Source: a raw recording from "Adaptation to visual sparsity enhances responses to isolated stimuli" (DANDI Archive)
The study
The authors image genetically targeted neurons of the motion-vision pathways in the optic lobe of living, head-fixed flies by two-photon microscopy during visual stimulation, and ask whether responses depend on stimulus sparsity, that is, whether contrast changes are rare and isolated or dense. The optic lobe has repeating columns, neighbours serving neighbouring points of the visual field.

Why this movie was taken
It is one recording of many, not chosen for its content, and may be uneventful. It shows Mi1 neurons (ON-pathway medulla cells) expressing GCaMP6f (brighter = more calcium) in a female, 2-7 days old; driver listed as R19F01. Top: fluorescence. Bottom: change from each pixel's clip median (grey none, white brighter, black dimmer). One plane; first minute of 15 min, 195 frames, 0 to 59.69 s, four raw frames averaged per frame, at a stated 13 raw frames/s (a conflicting 3 is also in the file). Stimuli and their times are not recorded; no spatial scale. Background subtracted, smoothed, fixed contrast; large alignment jumps undone in 42 raw frames. Speckle is photon noise; paired black and white edges may be motion, faint stripes stray stimulus light; whole-image jumps are not neural activity.

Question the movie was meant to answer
Does Mi1 calcium change during visual stimulation, and if so where, when and in which direction?

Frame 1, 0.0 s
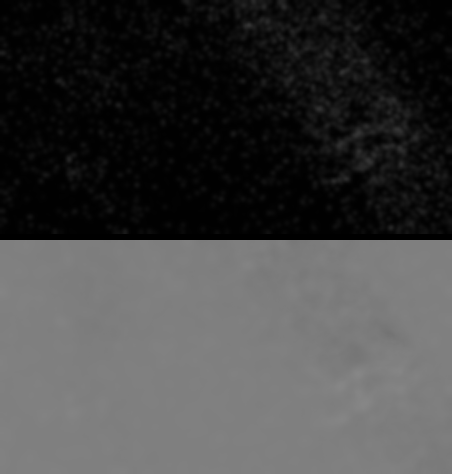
Mi1 neurons relay brightness increases into the fly's motion pathway, with about one cell per medulla column, so neighbouring cells report neighbouring points in visual space. In other work, photoreceptors excited by light inhibit L1, which then releases less glutamate. Mi1, normally held down by that glutamate, depolarises, calcium enters, and it releases acetylcholine onto T4 dendrites, where direction selectivity first arises. Light increments should therefore raise GCaMP6f fluorescence within a few hundred milliseconds, and darkening may lower it slightly. The experiment asks whether these responses scale with how rare or crowded the contrast changes are.

Here the Mi1 neurites are near their resting level. Their fluorescence is weak and grainy, forming a broad oblique band with a few brighter strands, probably arbors within a medulla layer, although the layer and single columns cannot be identified. Low resting calcium, modest expression or a plane that grazes the arbors could each explain the dimness. Compared with the clip median, the strands are marginally brighter and nearby neuropil marginally dimmer. Such adjacent opposite changes could reflect a slight tissue shift as easily as local calcium differences, so this frame shows no clear response and serves as a baseline.

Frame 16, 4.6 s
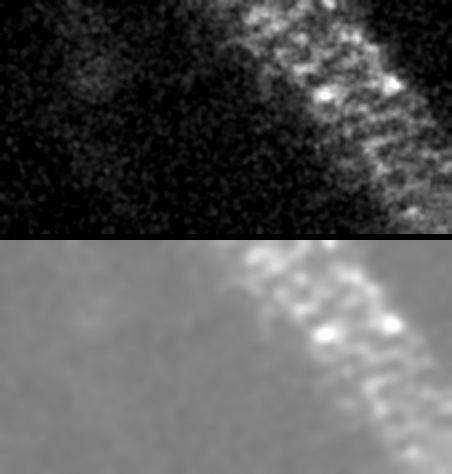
The Mi1 population undergoes a large calcium rise at a flash of light, as expected if the increment reaches many columns together and relieves glutamate inhibition from L1. Photon grain in tissue-free parts of the field roughly doubles at 4.0 s and nearly triples by 4.3 s. Another fly recorded the same way shows added grain at about the same moment, so it is probably stray stimulus light. At 4.0 s the band is still at its floor; GCaMP6f then climbs about thirteen-fold by 4.6 s along the whole visible band. Leftover stray light amounts to only about 3% of that rise and cannot account for it. A weaker, patchier rise at 0.6 s came without added grain and had faded by 1.5 s, so it is not tied to such a flash and may reflect the start of imaging.

Two compact spots at opposite edges of the band are brightest, perhaps denser terminals or more strongly driven cells. The mesh of bright processes shows that the earlier dimness was not simply poor expression. The image also jumps slightly as the light comes on, so a focal change could add a little, but an ON response is the best reading.

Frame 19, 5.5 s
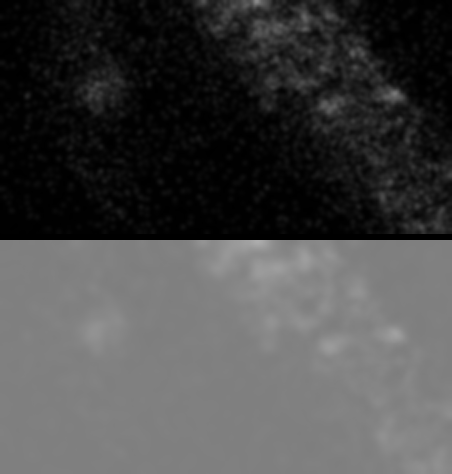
The Mi1 arbors clear calcium after the light goes off, as expected if L1 again releases glutamate, calcium entry closes and pumps remove what remains while GCaMP6f releases its bound calcium. The stray-light grain is back at its dark level by 5.2 s, whereas the band still holds half its peak then and decays onward with a time constant of about 0.4 s. A signal that outlasts the light cannot be the light itself, and the smooth decay fits the sensor. The two compact spots fade too yet remain the brightest points, and strands cross the band between them midway through the decline. They may therefore be swellings of processes running along the same column, though this plane cannot prove it.

A faint patch away from the band, perhaps a cell body or another arbor, peaks about 0.6 s later than the band and is still near its peak as the band dims. It may handle calcium more slowly. The spots shift slightly as the light ends, so a small change of focus may also contribute, but it does not explain the regular decay along the whole band.

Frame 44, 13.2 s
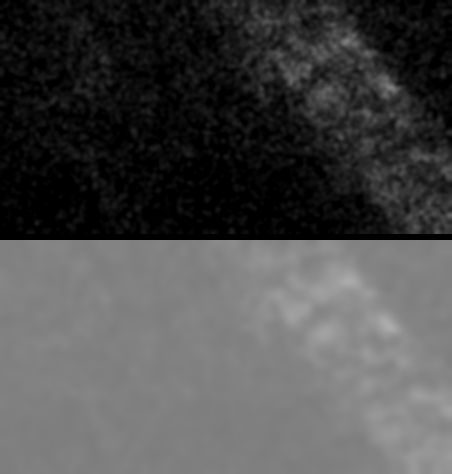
The Mi1 arbors respond to a regular train of light flashes, each one lifting L1's inhibition and letting calcium in. Stray-light grain marks flashes of roughly a second at about 6.2, 8.3, 10.2 and 12.3 s, and GCaMP6f peaks at 6.8, 8.6, 10.8 and 12.9 s, falling nearly to its floor between. The cycle is close to 2.05 s, and the 4.6 s rise was its first member. The band is now on the falling side of its latest response.

The responses are transient. Calcium starts to fall while the grain shows that light is still on, so Mi1 reports the increment more than the steady brightness. These four peaks are about eight- to tenfold above the floor, smaller than the first; that could be adaptation, but the image is displaced by different amounts in each flash, so the comparison is weak. The jumps come with the light and some may be alignment errors rather than movement of the brain.

Parallel strands crossing the band and swellings at its edges fit columnar Mi1 neurites, though single cells remain unresolved. The whole band rises together, as a field-wide flash should make it do.

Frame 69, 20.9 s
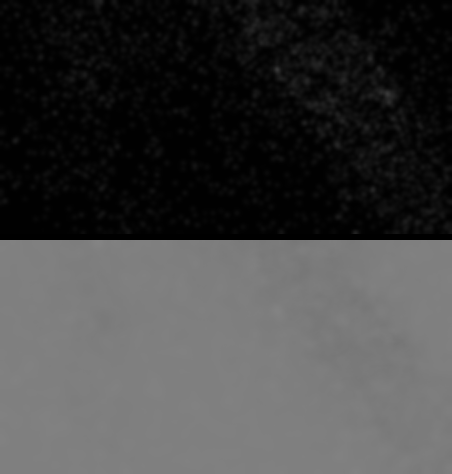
The Mi1 arbors answer two more flashes and then fall quiet because the flashes stop. Stray-light grain returns at about 14.2 and 16.3 s, still on the same two-second cycle, and GCaMP6f peaks at 14.8 and 16.9 s, making seven responses in all. The grain is back at its dark level by 17.5 s and does not return. GCaMP6f meanwhile decays with a time constant of about 0.4 s, reaches its floor by 18.5 s and stays there in every frame until now, slightly below the clip median. With no further increments, L1's glutamate should hold Mi1 down while pumps keep calcium low.

The last two peaks are a little larger than the four before them, so the responses do not simply run down. Brightness does not follow focus either: swellings are still distinct in the dimmer arbors at 15.7 s, whereas at 17.2 s the band is bright but blurred. The arbors lag the grain at both onset and decay, and their rise far exceeds the leftover stray light, so a light-driven calcium response explains this train much better than changing detection or refocusing.

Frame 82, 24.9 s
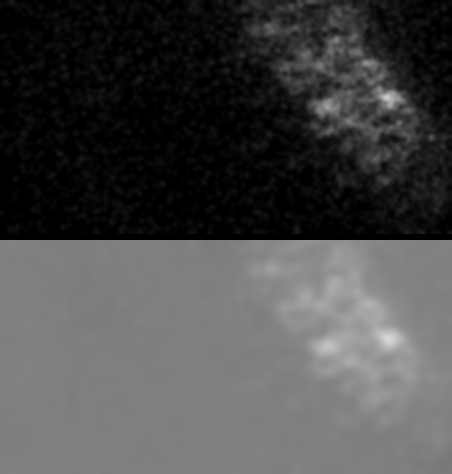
The Mi1 arbors end a quiet spell of roughly six seconds with an abrupt calcium rise, as expected if a light increment cuts L1's glutamate release and lets many Mi1 cells depolarise together. GCaMP6f stays at its floor through 24.3 s, doubles at 24.6 s and is about six times the floor by 24.9 s. That onset is fast enough for the sensor and contrasts with the flat baseline before it.

The field does not fill with grain as it did at each flash, and off-band tissue barely departs from its median, so a general change in illumination cannot explain the rise. The stimulus is probably also different: dimmer or more local than the flashes. The swelling at one edge of the band brightens close to where it was faintly visible at rest, making sideways movement an unlikely cause, although a focal shift remains possible.

The rise is not uniform: two opposite swellings lead in brightness, and the band's far lower end stays dim. Columns there may view an unstimulated part of visual space, or their arbors may lie partly out of plane.

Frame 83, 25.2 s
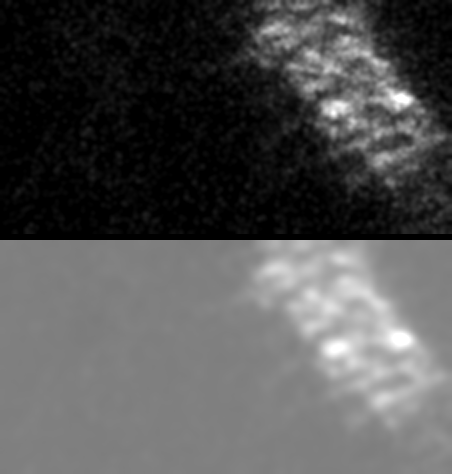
The Mi1 arbors are still loading with calcium, as expected if depolarisation from the light increment persists and calcium entry outpaces removal. GCaMP6f roughly doubles along much of the band in about 0.3 s while off-band tissue stays near its median, favouring a signal confined to the arbors. The two opposite swellings remain brightest, perhaps because they hold more membrane and sensor or admit more calcium.

The rise now reaches further down the band, where strands crossing it emerge around dark gaps. My suggestion that columns at the lower end might be unstimulated is therefore weakened: at least some were probably only dim early in the rise, although the extreme end remains faint.

Both swellings shift together by about half a swelling's width, keeping their spacing, so the tissue also moved sideways. That cannot brighten the whole band, but the sharper strands mean refocusing may add to the calcium rise.

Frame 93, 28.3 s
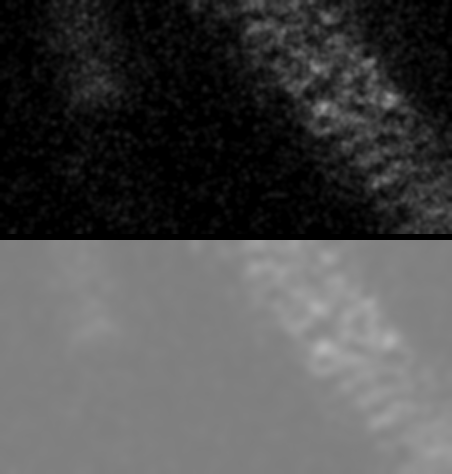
The Mi1 arbors hold high calcium for about two seconds and then clear it together, as expected if bright parts of the stimulus persist and then give way to darkness, letting L1's glutamate close down calcium entry. GCaMP6f stays strong along the band from 25.8 to 27.4 s, then reaches half its peak within 0.3 s of 28.0 s everywhere along the band. Swellings and crossing strands are still recognisable as they dim, so calcium removal explains the fall better than defocus. In another fly, Tm2 cells, which report darkening, load calcium sharply at 28.0 s of the same session, so a shared visual darkening is the likely cause.

The band's ends brighten about 0.7 s after its middle, with the lower strands resolved by 26.8 s. Those columns may have been stimulated later, though the image also shifts sharply between 26.2 and 26.5 s. The off-band patch appears later still, at half its peak by about 26.5 s, and continues into a faint strip alongside the band, so it may be another Mi1 arbor layer rather than a cell body. It now dims more slowly than the band, which fits slower calcium clearance there.

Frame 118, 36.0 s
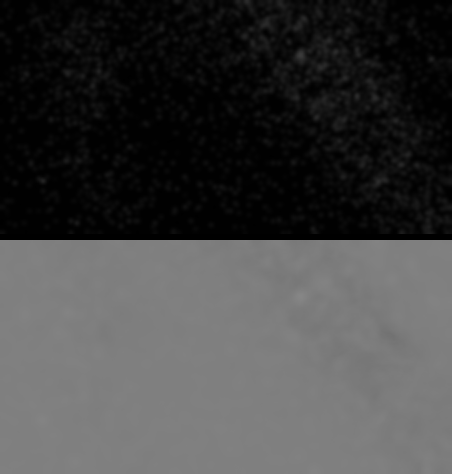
The Mi1 arbors finish clearing calcium and settle into a second quiet state, as expected if light increments stop and renewed glutamate from L1 keeps their calcium channels largely closed. GCaMP6f falls from its partly decayed level to slightly below the clip median by 29.5 s, then stays there until now. This quick fall followed by a flat floor, at the same level as the earlier one, fits the end of a drive better than slow bleaching. Near this floor, the sensor may scarcely report further hyperpolarisation, so the darkening cannot be read as strong inhibition.

The off-band patch remains faintly visible until about 30.5 s, after the band has reached its floor, and decays about half as fast as the band, so calcium may clear more slowly there.

Now a small spot in the band is slightly brighter while the far edge, where a swelling lay, is slightly darker. That pairing suggests tissue displacement rather than one column responding. The quiet spell resembles the earlier one in length, and no stray-light grain interrupts it, so a dark or unchanging screen is likely although its brightness is not reported.

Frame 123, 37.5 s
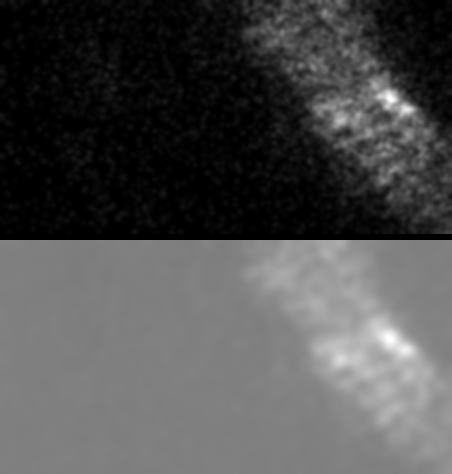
The Mi1 arbors leave their quiet state with another calcium rise, as expected if light increments again relieve L1's inhibition. GCaMP6f barely lifts off its floor at 36.3 s. By 36.6 s the two opposite swellings and the neuropil between them brighten, then strands crossing the band emerge lower down, and the far lower end is clearly bright only by 37.5 s. The upper end also trails the middle and is still dimmer at 37.5 s. Off-band tissue stays near its median throughout, again arguing against a general illumination change.

Mi1 cells in another fly begin to load calcium at about the same moment of the same session. Two brains are unlikely to move or become aroused in step, so a scheduled visual stimulus is the best cause.

The climb already lasts more than a second, slower than GCaMP6f's own rise, so the drive probably builds or recruits columns progressively, from the middle outward. The previous rise also began in the middle. The swellings shift and strands blur by 37.5 s, so movement still affects the detail. This onset follows the last by roughly 12 s, too few repeats to establish a stimulus cycle.

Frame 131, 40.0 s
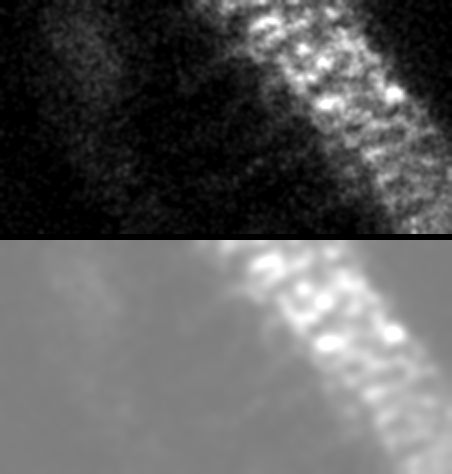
The Mi1 arbors do not hold steady calcium during this active spell but fluctuate, as expected if drive lapses and returns faster than calcium fully clears. GCaMP6f is strong from 37.8 to 38.5 s, falls to roughly half by 39.4 s without reaching its floor, then climbs by 40.0 s to its strongest level of this bout. The two swellings remain recognisable through the dip, so it is probably a real lapse in drive rather than simple defocus. In another fly, Tm2 cells that report darkening load calcium from 38.8 s, which supports a darkening as the cause of the dip.

The balance also changes. The lower columns are already recovering at 39.4 s while the upper ones are still falling, and the upper band has caught up by 40.0 s. A stimulus reaching the columns in turn could do this, although the image also shifts back during the dip.

Faint processes now run from the band toward the off-band strip, which brightens at 40.0 s but barely did at the first peak. Mi1 arborises in layers M1, M5 and M9/10 [PMC6845231], so these may be connecting neurites and the strip another layer, though its separate timing needs explaining.

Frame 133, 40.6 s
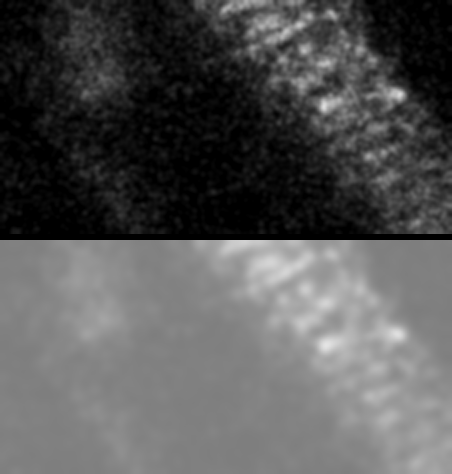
The Mi1 arbors begin clearing calcium again, as expected if the light increment ends and L1's glutamate closes calcium entry while pumps remove what remains. GCaMP6f slips by about a tenth along the band by 40.3 s, then falls to about 60% of its peak by 40.6 s, a pace the sensor can follow, and it remains well above its median. The two swellings stay almost in place and strands crossing the band are still resolved, so neither sideways movement nor simple defocus accounts for the fall. The lower columns are now faintest, while strands at the upper end hold more signal, perhaps because drive there lasted longer or the plane tilted.

The off-band patch and the strip below it instead double by 40.3 s and persist as the band dims, which argues against uniformly falling illumination. They rise later than the band and together with each other, as one continuous arbor layer would. The processes linking band and strip are still visible at 40.3 s and fade with the band. The second-layer reading therefore stands, but this layer either loads later, belongs to columns stimulated later, or came into focus late.

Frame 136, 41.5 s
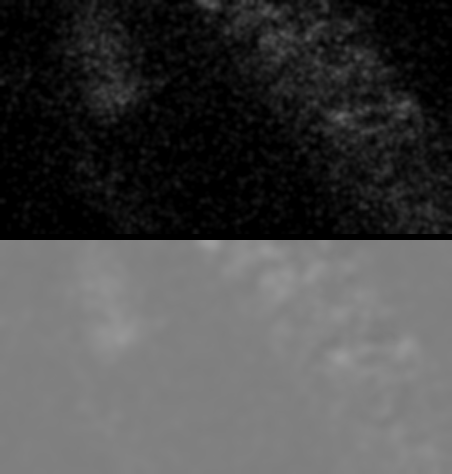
The Mi1 arbors clear most of their remaining calcium, as expected if drive has stopped and pumps outpace entry while GCaMP6f releases its calcium. The band's fluorescence falls by a similar fraction at each step, with a time constant of about 0.5 s, and ends close to its median by 41.5 s. This exponential decline fits passive recovery after a drive ends. The two swellings lose their lead but stay recognisable, and the process linking them is still traceable, so blur alone does not explain the fall.

The off-band patch also fades, losing about 60% between 40.6 and 41.5 s, but it decays about half as fast as the band and so now rivals it. The strip below it falls at an intermediate pace. The patch outlasted the band after earlier bouts too, so slower clearance there, perhaps in neurites with more volume per unit membrane, looks likelier than a chance refocus. Different decay rates do not by themselves separate patch from strip, and both could still be parts of one arbor layer. By 41.5 s swellings and patch shift together, showing sideways tissue movement.

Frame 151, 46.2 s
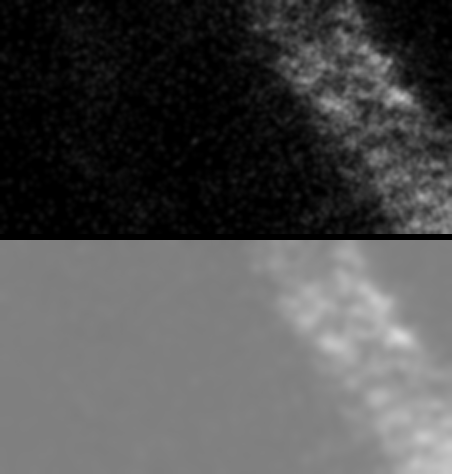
The Mi1 arbors finish clearing calcium, rest briefly, then load again, as expected if L1's glutamate holds them down until new light increments lift that inhibition. GCaMP6f reaches its floor by 43.1 s and stays there through 45.5 s. At 45.8 s the lowest columns lead, with about twice the signal of the upper and middle ones, and by 46.2 s the whole band is many-fold brighter with the lower end still ahead. Off-band tissue stays near its median, again arguing against a general illumination change. Mi1 cells in another fly also load at about 45.7 s of the same session, so the onset is probably set by the stimulus.

The lower end trailed the middle in the two previous bouts, so late recruitment is not a fixed property of those columns. A stimulus arriving from the part of visual space they view would explain the new order. This quiet spell is shorter, and the onset comes roughly 9 s after the last, against a fixed 12 s cycle.

The off-band patch again outlasts the band, fading by about 43.7 s, but does not brighten with it now. It may load later as well as clear more slowly, or the plane may have shifted.

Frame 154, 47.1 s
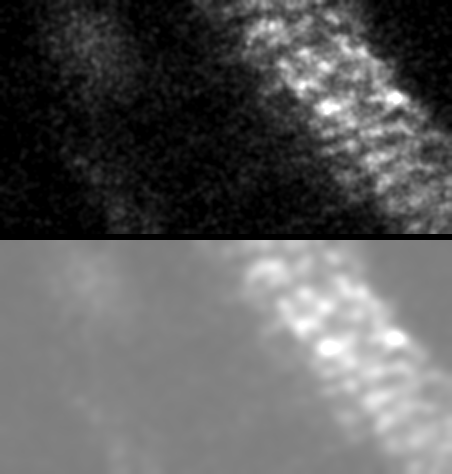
The Mi1 arbors load calcium in sequence along the band, as expected if a bright pattern moves across neighbouring points of visual space and lifts L1's inhibition column by column. GCaMP6f climbs at each step through the upper and middle band. The far lower end, which led at onset, is at its peak by 46.5 to 46.8 s and slips about a tenth by 47.1 s while the rest is still rising. Half-maximal signal comes at about 45.8 s at the lower end and 47.1 s at the upper end. The two opposite swellings brighten almost in place, so sideways movement cannot produce this order. A progressive tilt could mimic it, but the band's sharpness hardly changes.

The off-band patch and strip stay faint through 46.5 s, then emerge by 46.8 s and strengthen by 47.1 s, about a second after the band. A late rise, like the patch's slow fall after earlier bouts, fits slower calcium there. However, strands crossing the band extend past its former edge over the same 0.6 s, so refocusing may reveal part of both regions.

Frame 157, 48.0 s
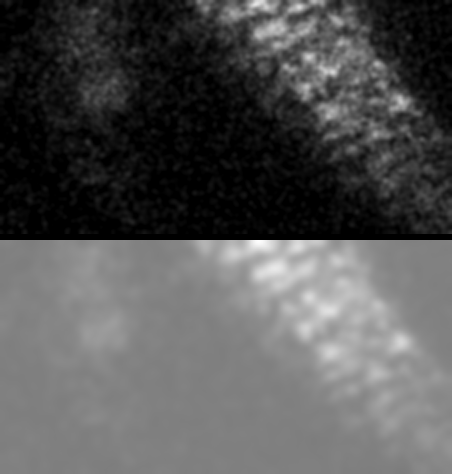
The Mi1 arbors begin clearing calcium from the lower columns upward, as expected if the bright pattern leaves the part of visual space they view first and L1's glutamate closes calcium entry there while the upper columns are still depolarised. GCaMP6f fades at the lower end by 47.4 s, while the two opposite swellings and the upper band stay bright. The swellings weaken by 47.7 s, and the middle drops clearly by 48.0 s. The uppermost columns peak only at 47.7 s and still hold most of their signal.

The lower end brightened first and is now first to fade, so onset and offset travel the same way along the band, each taking about a second. A bright region with an advancing and a trailing edge would do this. In another fly, Tm2 cells that report darkening load calcium between 47.2 and 47.9 s of the same session, also in sequence along their band, which supports a dark edge following the bright one. Tilt of the plane is less likely, since the swellings shift little and the strands stay sharp.

The off-band patch becomes rounder and more compact by 47.7 s and then persists, while the strip fades sooner. That change of shape suggests some refocusing as well as slower calcium clearance.

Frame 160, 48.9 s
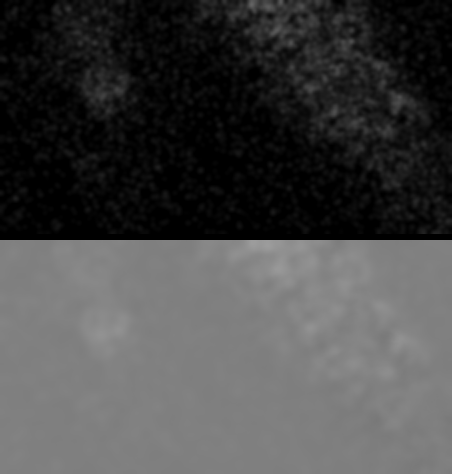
The Mi1 arbors now clear calcium along the whole band, as expected once drive has ended in the upper columns too and L1's glutamate closes calcium entry there. GCaMP6f drops at every step and loses about 70% of its brightness within 0.9 s, a pace compatible with the sensor, though it stays above its floor. The uppermost strands start to fall at 48.0 s and are clearly dimmer by 48.3 s, when the lower end is already down to about a fifth of its peak. The upper columns pass half their peak at about 48.4 s, about a second after the lowest, so the delay is real and agrees with a stimulus edge that crossed their receptive fields in turn.

At 48.3 s the two swellings hardly move and strands in the dimming lower band are still resolved, so calcium removal explains the fall better than defocus. The strands blur later, so refocusing may deepen the loss.

The off-band patch loses nearly half its signal over the same time and now rivals the band, because it decays less than half as fast. This repeated lag supports slower calcium clearance there, perhaps in a cell body, thick neurite or another arbor layer.

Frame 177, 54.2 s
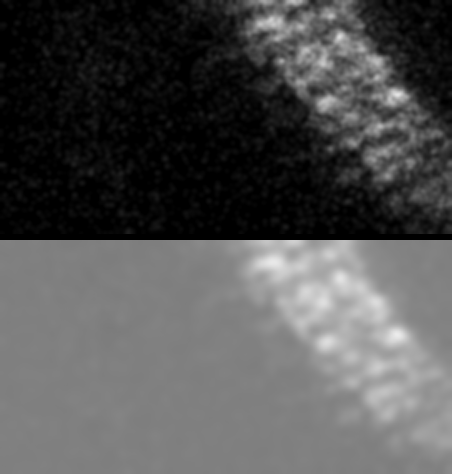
The Mi1 arbors finish clearing calcium, rest for roughly three seconds and load again, as expected if L1's glutamate holds them down until light increments relieve it. GCaMP6f is near its floor by 49.8 s and stays there through 52.6 s. By 53.2 s the upper and middle band, including one edge swelling, brighten weakly, and by 54.2 s the whole band is several-fold brighter. Off-band tissue stays near its median, again arguing against changing illumination.

The upper columns now lead and the lower end is last and dimmest, only starting to fill when the upper ones are already strong. This is the reverse of the order at 45.8 s, as expected if the bright pattern now enters from the opposite side of visual space. Bright spots recur along both edges, joined by crossing strands, as repeated columns would look, although single cells remain unresolved.

The off-band patch fades by about 51 s and is still dark at 54.2 s, about a second after onset. It has lagged the band at each recent onset, so slow or later loading there remains as plausible as a shifted plane.

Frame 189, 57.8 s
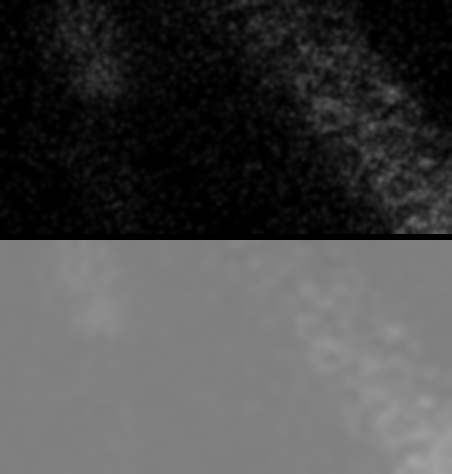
The Mi1 arbors hold high calcium for about two and a half seconds and then clear it from the upper columns downward, as expected if a bright pattern persists over their receptive fields and its trailing edge then lets L1's glutamate close calcium entry in turn. GCaMP6f strengthens by 54.8 s, with the two opposite swellings leading, stays high through 56.6 s, then falls steeply and nears its median by 57.8 s. The upper end passes half its peak at 56.8 s and the lower end at 57.7 s.

The columns also dip and recover before the fall. At 56.0 s the upper band is at or near its peak while the lower band has lost about a third; the lower end then peaks last, at 56.9 s. With the tissue within a few pixels of its place and its sharpness steady, a second wave of drive passing down the band explains this better than tilt. Onset and offset both ran upper to lower, the reverse of the order at 45.8 to 48.0 s. Tm2 cells in another fly, which report darkening, load calcium from 56.2 to 56.7 s of the same session, close to the turning point here.

The off-band patch emerges faintly by 54.8 s, peaks around 56.0–56.6 s and decays less than half as fast as the band.

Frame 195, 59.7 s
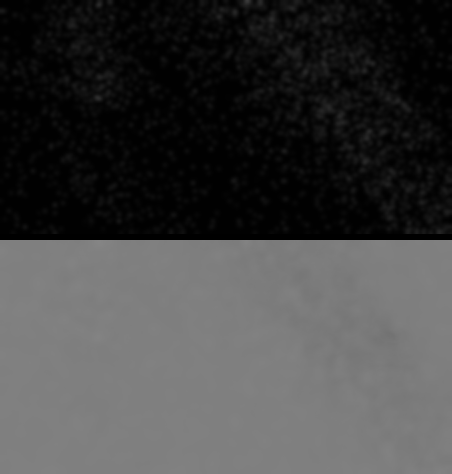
The Mi1 arbors finish clearing calcium and return to rest, as expected if the drive has ended and L1's glutamate again keeps calcium entry low. The band's GCaMP6f fades over about a second and sits at the same floor as every earlier quiet spell from 59.1 s to the end, so bleaching is negligible. Because the median includes active periods, this floor marks rest rather than active inhibition.

The upper and middle columns reach the floor first, dipping below the median by 58.5 s, while the lower end stays above it until about 58.8 s. It was last to load and last to clear in this bout, which fits a stimulus that reached and left its part of visual space last. The off-band patch outlasts the band again and is near its baseline by 59.1 s; its decay is more than twice as slow.

Across the minute, the Mi1 arbors first answered seven light flashes on a two-second cycle and then four longer bouts in which the order of columns changed. The flash timing and the match with other flies make visual ON responses very likely, but the stimulus pattern is not recorded and nothing here tests dependence on sparsity.

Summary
Mi1 neurons, about one per medulla column, carry brightness increments to the T4 motion detectors. In other work, light reduces glutamate release from L1, which lets Mi1 depolarise and take up calcium.

Here the Mi1 arbors, lying in one band that is probably a medulla layer, responded in two phases. From 4.0 to 17.2 s, seven light flashes of roughly a second came every 2.05 s, shown by photon grain that rose over the whole field. After each one, GCaMP6f rose eight- to fourteen-fold above its floor, peaked at 4.6, 6.8, 8.6, 10.8, 12.9, 14.8 and 16.9 s, and decayed with a time constant of about 0.4 s. Calcium usually began to fall before the light ended. The arbors were quiet from 18.5 to 24.3 s. Four longer bouts, without field-wide grain, then began near 24.6, 36.4, 45.7 and 53.0 s, each lasting about three to five seconds. The floor between them was the same throughout, so bleaching was negligible.

The flashes drove the whole band together. In the last two bouts the columns loaded and cleared in sequence, from the lower end upward near 46 to 48 s and from the upper end downward near 54 to 58 s. Single cells were unresolved, and image shifts altered some of the detail.

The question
Yes: Mi1 calcium changed, and the clear changes were increases above a low floor that returned to it. Their place was the arbor band, with two opposite swellings often brightest. The best evidence is the flash train, because the stray light serves as a stimulus marker: calcium is still at its floor at 4.0 s, when the grain begins, and is thirteen-fold higher at 4.6 s, and it outlasts the grain at 5.2 s. Another fly's recording has grain at the same times.

The later bouts are visual too, very probably. Mi1 cells in another fly rose and fell at nearly the same session times (correlation 0.88 at zero lag), and OFF-pathway Tm2 cells in a third fly lost calcium early in at least three bouts and gained it sharply near their ends. The slight dips below the median mark rest, not demonstrated inhibition. The exact pattern is not recorded, and dependence on sparsity cannot be judged.

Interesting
1. The order of columns reversed between bouts, taking about a second to cross the band, and onset and offset ran the same way within each of the last two bouts. The other Mi1 recording and the Tm2 recording also show sequences that reverse between these bouts. A bright region with moving edges travelling in different directions would explain this. I am fairly confident of the sequence and moderately confident of the cause. Receptive-field mapping of the same columns, with the stimulus log, would test it.

2. The off-band patch and strip rose later than the band in all four long bouts, by about one to two and a half seconds, and the patch decayed about half as fast. Faint processes link them to the band, so they may be another Mi1 arbor layer with slower calcium, or columns stimulated later; a shifted plane is also possible. My confidence is low. Volumetric imaging with a calcium-insensitive marker and tracing of single Mi1 cells would separate these.

3. The bout beginning near 36.4 s dipped by 39.4 s and then peaked again at 40.0 s. The dip matches the darkening seen by Tm2 cells in another fly, but the other Mi1 fly shows no second peak. These columns may view a different part of the pattern, or they may rebound after the darkening; this is a guess. Repeats of the same stimulus, with receptive fields mapped, would tell.

